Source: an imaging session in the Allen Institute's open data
# Deep visual cortex answers a picture once when the mouse runs, but can answer twice when it rests

A mouse trained to report changes in a stream of pictures was, for the first time, shown the stream with nothing to earn. It spent the hour swinging between stillness and fast running. The excitatory neurons deep in its primary visual cortex produced about the same total activity in both states, but at different times and with different cells in the lead. During running, selective cells fired soon after each picture appeared. At rest that response weakened, and some pictures drew a second volley after they had gone.

The mouse's own eye also left a clear mark on the circuit. An eye movement made an unchanged picture act much like a new one. And a group of five cells that looked like a spontaneously active assembly turned out to fire when the eye closed.

## The circuit and the experiment

Primary visual cortex receives the retina's signals through the thalamus, mainly in layer 4. Layer 5, just below, sends much of the cortex's output to the rest of the brain. The 138 cells described here lay in one plane 375 micrometres down, probably near the border of those layers. They carried the calcium indicator GCaMP6f and were imaged 31 times a second in a 14-week-old male mouse, head-fixed on a running disc.

Eight natural pictures, familiar from 12 earlier sessions, were flashed for 250 ms with 500 ms of grey between flashes. One picture repeated, typically 12 times, and then gave way to another. There were 352 such changes, and 197 flashes were left out. Five minutes of blank grey came before and after, and ten repeats of a 30-second film ended the session. The lick spout was withdrawn.

"Activity" below means the summed size of calcium events, a stand-in for firing that favours bursts and misses many single spikes. "Fluorescence" is the cell's continuous signal with the glow of the surrounding tissue removed. Ranges in brackets are 95% confidence intervals.

Activity was sparse. The median cell gave 2.3 events a minute during the flashes. Although 89 cells (64%) distinguished among the pictures, only 11 gave an event on more than a quarter of the showings of their best one.

## 1. Rest adds a late volley

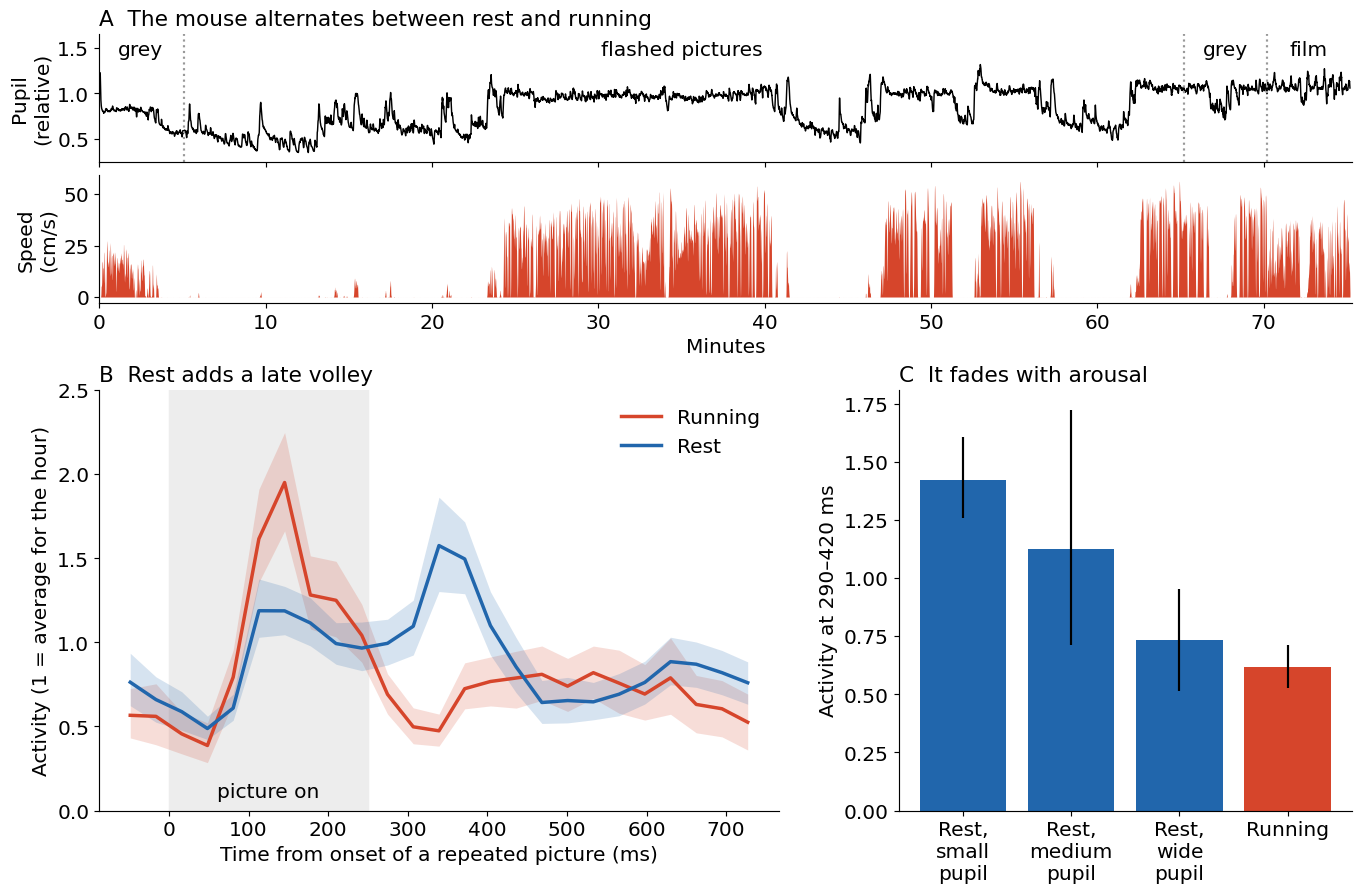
The mouse was still for 54% of the flashes and ran, typically at 33 cm/s, for 40% (panel A). At rest its pupil shrank to about 63% of its running diameter.

During running, the population answered a repeated picture with one peak at about 145 ms, and dipped just after the picture vanished (panel B). At rest the first peak was lower, and a taller one arrived at 340 ms. A faint third bump followed at 630 ms. Activity between 290 and 420 ms was 2.1 times as high at rest as during running (1.7–2.6). Yet over the whole flash cycle, running activity was 0.91 of resting activity (0.79–1.05). An average over time would have shown almost no effect of state.

The late volley followed arousal, as judged by the pupil, more closely than leg movement. In the motionless mouse it was 1.9 times as large with a small pupil as with a wide one, and stillness with a wide pupil looked much like running (panel C). It returned in each long rest, so slow drift does not explain it. It also survived matching the direction of gaze, removing the surrounding glow, and leaving out its five largest contributors. It depended on the picture, however. Late activity at rest exceeded that during running more than twofold for six pictures, but formed a strong volley, about 2.6 times the level before the flash, for only three.

The spacing of the peaks, 200 to 300 ms, suggests a mechanism. Mouse visual cortex has a 3–5 Hz rhythm tied to its loop with the thalamus (Nestvogel and McCormick, 2022), and familiar stimuli evoke oscillations near 5 Hz (Gao, Lim and Chubykin, 2021). The late volley may be a rebound in that loop after the inhibition that follows picture onset. But it also falls 90 ms after the picture disappears, so it could be a response to offset that arousal suppresses. With only one flash duration, the two cannot be separated. The strong dependence on pupil size also differs from a report that the 3–5 Hz rhythm is about equally likely at high and low arousal (Einstein and colleagues, 2017).

## 2. Running amplifies the onset response and makes it clearer

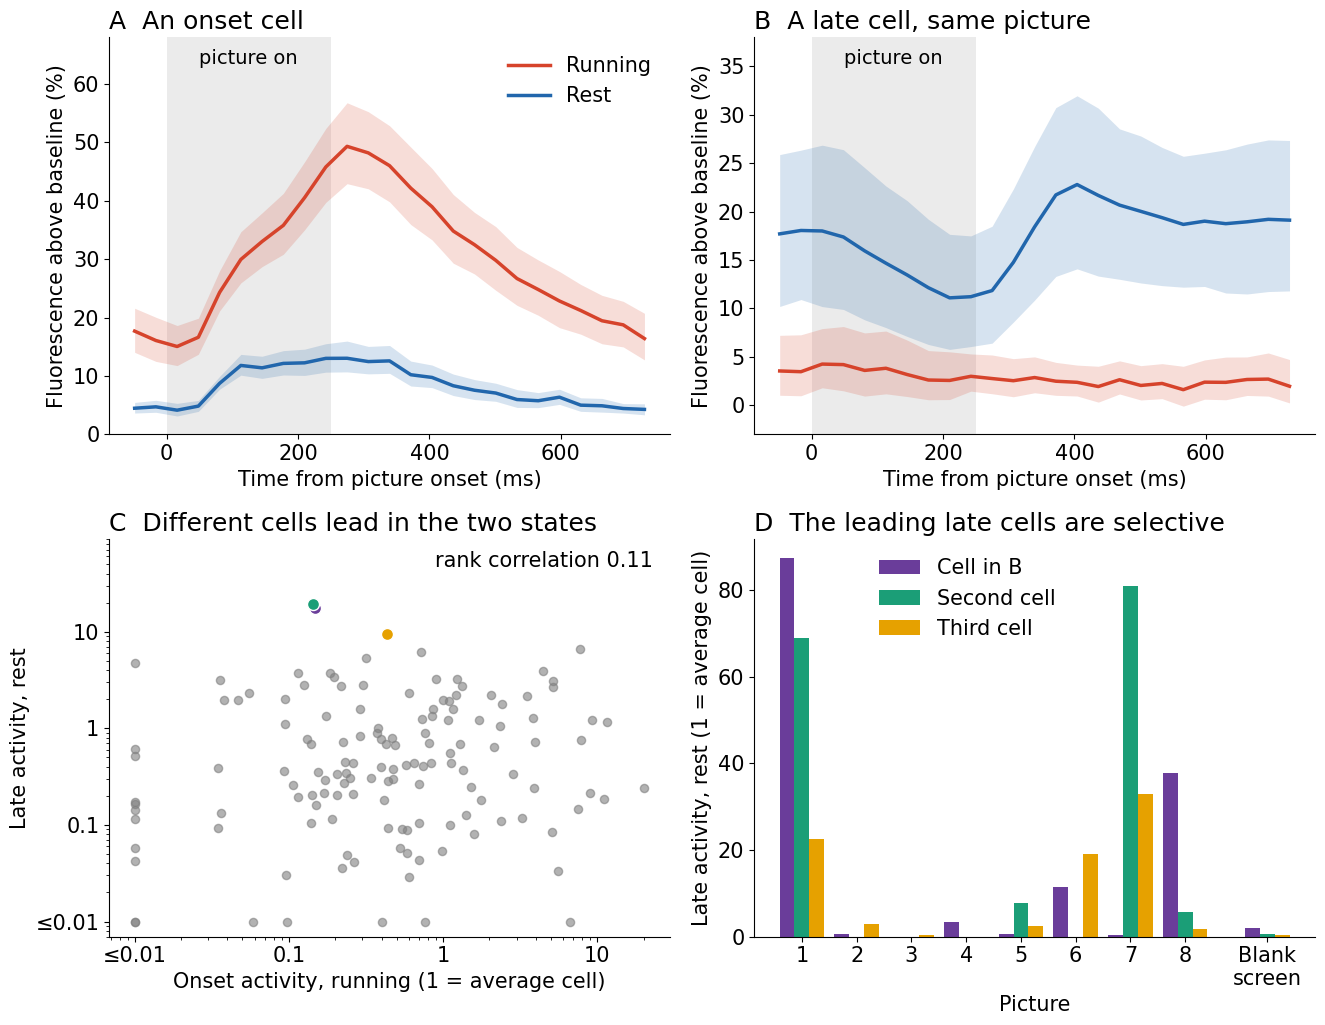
Cells that responded at picture onset gained a great deal from running (panel A shows one). Of 45 clearly driven cells, 42 gave a larger fluorescence response to their best picture, by a median factor of 2.4, and 37 kept the same best picture. Summed onset activity rose only 1.3-fold, and not reliably once gaze was matched, but that sum includes ongoing firing. The rise above the level before the flash roughly doubled. Half of all onset activity came from 22 cells at rest and from 11 during running. Much of that narrowing reflects widespread background firing at rest: for the rise alone, the counts were 13 and 9.

The gain was far from uniform across pictures. Running tripled the population's onset activity for two pictures and cut it to between a third and three-fifths for two others. State therefore changed which pictures drove these cells hardest, although in each tripling three cells supplied about half or more of the gain.

The message also became much clearer. The rise in fluorescence on a single held-out flash identified the picture 92% of the time during running and 64% at rest, where chance is 12.5%. With gaze matched, the figures were 92% and 58%. Within rest, accuracy climbed from 54% with the smallest pupils to 69% with the widest. The information was widely shared: without the 11 leading cells, accuracy during running was still 84%.

Better coding during running is well established, and has been attributed to more reliable single cells (Christensen and Pillow, 2022). A plausible account here is that arousal strengthens both visual drive and local inhibition. Well-driven cells would then gain while background firing is held down. Inhibitory cells were not recorded, so this is a guess.

## 3. A few picture-selective cells lead the late volley

Thirteen cells supplied half of the late activity at rest, and only one of them was among the 11 that supplied half of the running onset response. Across all cells, the two contributions were unrelated (rank correlation 0.11, panel C above). Part of that separation is between states rather than moments. Within rest, cells that were active at onset also tended to be active late (0.59), though their rises above background were only weakly related (0.2). Panel B shows a late cell. Its signal fell while the picture was on and rose when the picture ended, and it was nearly silent during running.

Three cells supplied nearly half of the extra late activity at rest, and they were sharply selective (panel D). Each gave 68–92% of its late activity after just two of the eight pictures. After its best picture, each was tens of times as active as when the mouse rested before a blank screen. Across the population, fluorescence in the late window identified the picture 46% of the time, some of which may be carried over from the onset response.

Cells that were busy at rest before a blank screen also had more late activity (0.54). But that idle activity predicted firing just before a flash even better (0.66), and the late rise above it only weakly (0.21). It said nothing about the onset response during running (0.03). Idle activity thus mainly marked the background on which the volley rode.

The idle circuit had its own pulse. During about two minutes of blank screen and small pupil, early in the session, the mesh of axons and dendrites between the cells brightened in surges about 160 ms long, 0.6 times a second. Cell events were at least five times as frequent during a surge, although each surge recruited only about four detected cells. Surges fell to 0.07 a second during stillness with a wide pupil and 0.02 during running. During the flashes, shared trial-to-trial fluctuation between pairs of cells was weak in both states, with correlations of about 0.03 or less.

The late volley is therefore more than idle activity set to the beat of the flashes. A reasonable guess is that each picture inhibits particular cells, which rebound as it ends, and that arousal suppresses the rebound.

## 4. Repetition weakens the onset response but builds up resting activity between flashes

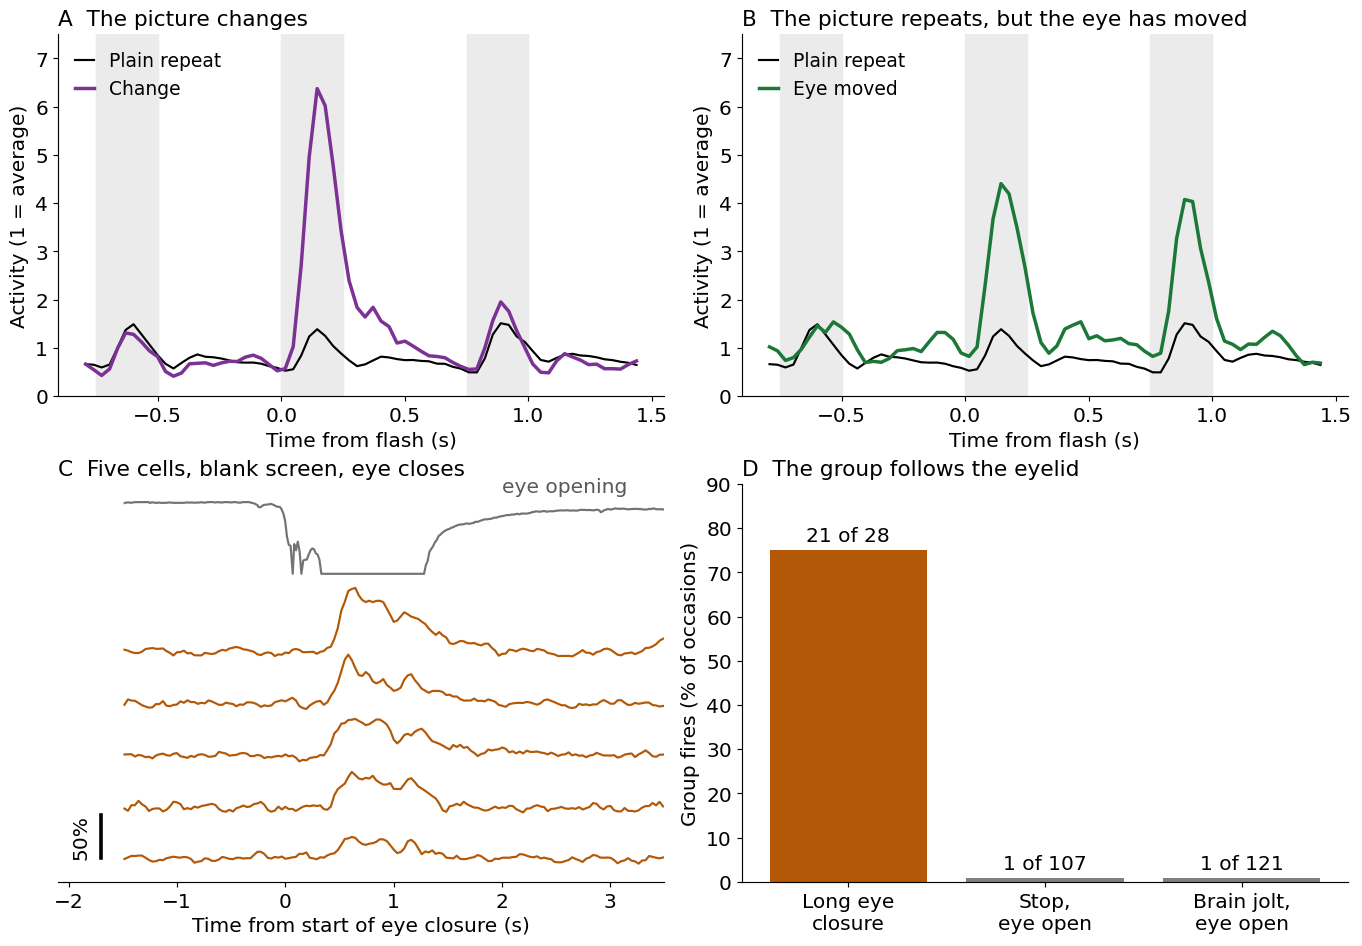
A change of picture drew a large onset response even with no reward at stake (panel A). During running, about eight cells gave an event on a change, against two on a repeat. Activity rose 4.3-fold during running and 2.4-fold at rest. That difference between states is doubtful, because fluorescence rose 2.0-fold and 2.5-fold. Either way the boost was brief. By the second showing, activity was back to 1.0–1.3 times its settled level.

The extra response was spread far more widely than the response to repeats. During running, the strongest 1% of cell–picture pairings carried 39% of the fluorescence response to repeats, but only 10% of the extra response to a change. The weakest 95% carried about 15% of the first and 60% of the second, each adding very little. A small core thus kept reporting the picture, while a wide fringe joined in mainly when it had just changed. Changes also cut through the resting state: a changed picture was identified 88% of the time at rest, against 64% for a repeat.

Activity in the grey gaps went the opposite way. At rest it was 1.4 times as high after the sixth to thirteenth showings as after the second and third (158 sequences, p = 0.0002). The late cell illustrated earlier grew about fourfold over that span for its best picture. There was no such build-up during running.

Depression of recently used synapses can explain the fading onset response, and has been proposed as the memory that mice use in this task (Hu and colleagues, 2021). Cells near threshold would lose the largest share of their response, as the fringe did. The build-up needs something else, perhaps slowly waning inhibition or gradual entrainment of the resting rhythm. It does not look like a prediction of the next flash, because omitting a flash produced no population burst in either state. Electrical recordings in this task likewise found no distinct omission response in visual cortex (Nitzan and Buzsáki, 2025).

## 5. An eye movement makes a repeated picture act like a new one

If the change response comes from fresh synapses, shifting the same picture on the retina should produce it too. The mouse supplied this test itself. On 65 occasions, while alert, it made a rapid eye movement in the grey gap between two identical flashes, after a spell of steady gaze.

The flash after the movement evoked 2.8 times the activity of the flash before it (1.8–4.6), or 1.7 times the fluorescence (panel B above). Relative to an ordinary repeat, an eye movement raised activity 3.1-fold and a real change 4.2-fold. The extra activity waited for the picture and peaked at the usual onset time. The following flash was enhanced too, but mostly when the eye had moved again. Without a further movement it fell to 1.5 times an ordinary repeat.

These cells therefore seem to register a change in their retinal input, whether the screen or the eye caused it. Eye movements often accompanied stops and starts of running, but allowing for speed, acceleration, pupil and gaze left an effect of twofold or more. Visual cortex also receives a non-visual eye-movement signal from the pulvinar, a higher thalamic nucleus (Miura and Scanziani, 2022), which could contribute. Release from adaptation is the simplest reading, but it is not the only one.

## 6. A tightly coupled group of cells fires when the eye closes

Five cells, 30 to 240 micrometres apart, stood out for acting together. All five preferred the same picture. Their responses to it rose and fell together from flash to flash (mean correlation 0.47, or 0.36 after allowing for running, pupil, gaze, brain motion and time). They also erupted together at scattered moments during other pictures and on the blank screen, which looked like spontaneous replay of that picture.

Nearly all the large eruptions coincided with moments when the eye tracker saw the eye closed or covered (panels C and D above). At least four of the five cells fired in 21 of 28 closures lasting half a second or more, typically brightening by 36–65%. They did not do so in any of 16 briefer interruptions. The mouse usually halted as its eye closed, but halting was not the cause: the group fired on only 1 of 107 stops with the eye open. It fired on only 1 of 121 comparable jolts of the brain with the eye open. The blank-screen periods held just two long closures, and without them the group's correlation there fell from 0.21 to 0.03.

The likely explanation is shared visual input. These may be cells driven by darkening, for which a closing lid, or a grooming paw, is a strong stimulus. Their favourite picture may be dark in the part of the scene they view, though that could not be checked. A touch or motor signal is also possible.

Shared preference did go with shared fluctuation more widely. Among well-driven cells, pairs with the same best picture were about twice as correlated during the flashes as other pairs (0.067 against 0.032 at rest). That fits common input or selective local wiring. But the most striking apparent replay in this recording was tied to the eye.

## 7. The film wakes cells that the pictures leave quiet

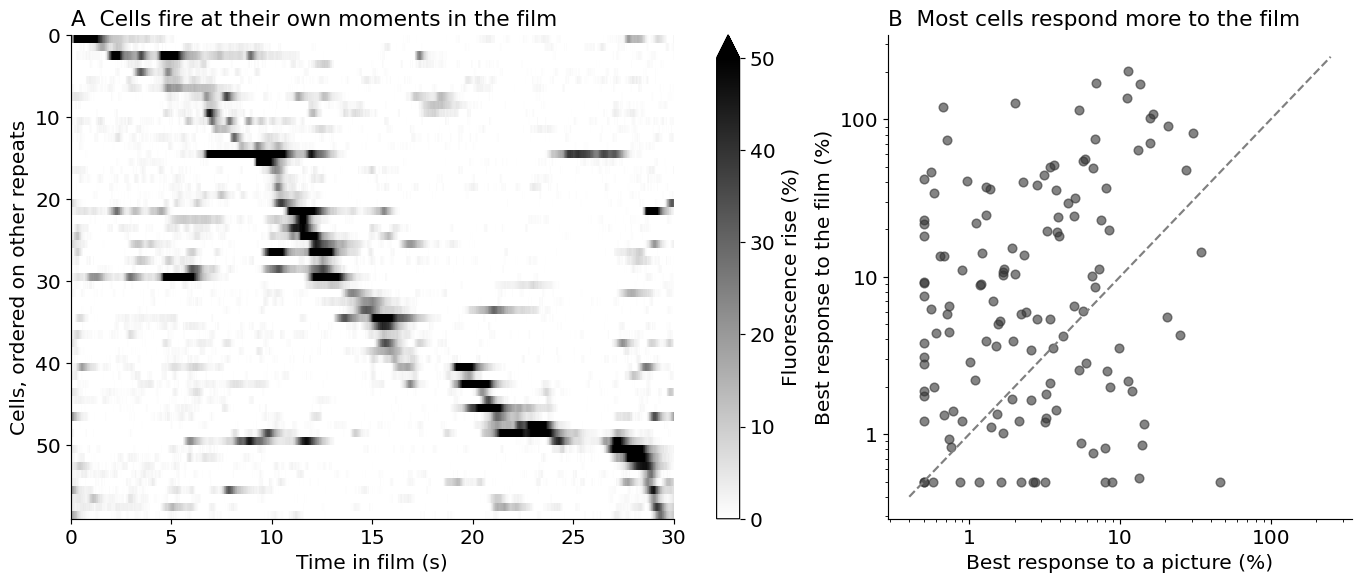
The sparse responses to the pictures did not mean that the tissue was unresponsive. Comparing running with running, the film evoked 3.8 times as much activity as the flashes, and 113 of the 138 cells were more active. In all, 109 cells (79%) followed the film reliably across repeats. Fifty-nine brightened by more than 10% at their best moment (panel A), against fewer than 20 for their best picture. A cell's best picture response barely predicted its best film response (rank correlation 0.18, panel B).

Seventeen cells neither followed the timing of the flashes nor distinguished the pictures, and 13 of them followed the film. Only four cells, 3%, showed no detectable response to anything shown. They still produced 0.3 to 1.1 events a minute. Cells were found by their activity, so wholly silent neurons would have been missed.

The film recruited more cells mostly by offering more to choose from. Restricting it to eight random moments cut the number of strong responders from 59 to about 24, not far above the count for eight pictures. Its lead in total activity probably owes much to the pictures' repetition: against only the first showing after a change, it shrank from 3.8-fold to 1.5-fold. The remainder could reflect motion, the lack of grey gaps, or familiarity, since trained pictures are known to evoke less activity than new ones (Garrett and colleagues, 2020).

## What this adds up to

In this one mouse, the response of deep visual cortex to a familiar picture depended on arousal and on what had just fallen on the retina. The aroused circuit gave an early, accurate report. The resting circuit gave a weaker report, followed for some pictures by a volley whose leading cells were selective and much quieter during running. A change of picture or a shift of gaze brought a much larger onset response.

Those patterns are measured. The rebound, synaptic depression and darkness-driven input offered to explain them are hypotheses. With no rewarded session for comparison, it also remains open whether the late volley belongs to passive viewing or appears whenever this cortex drifts into low arousal.

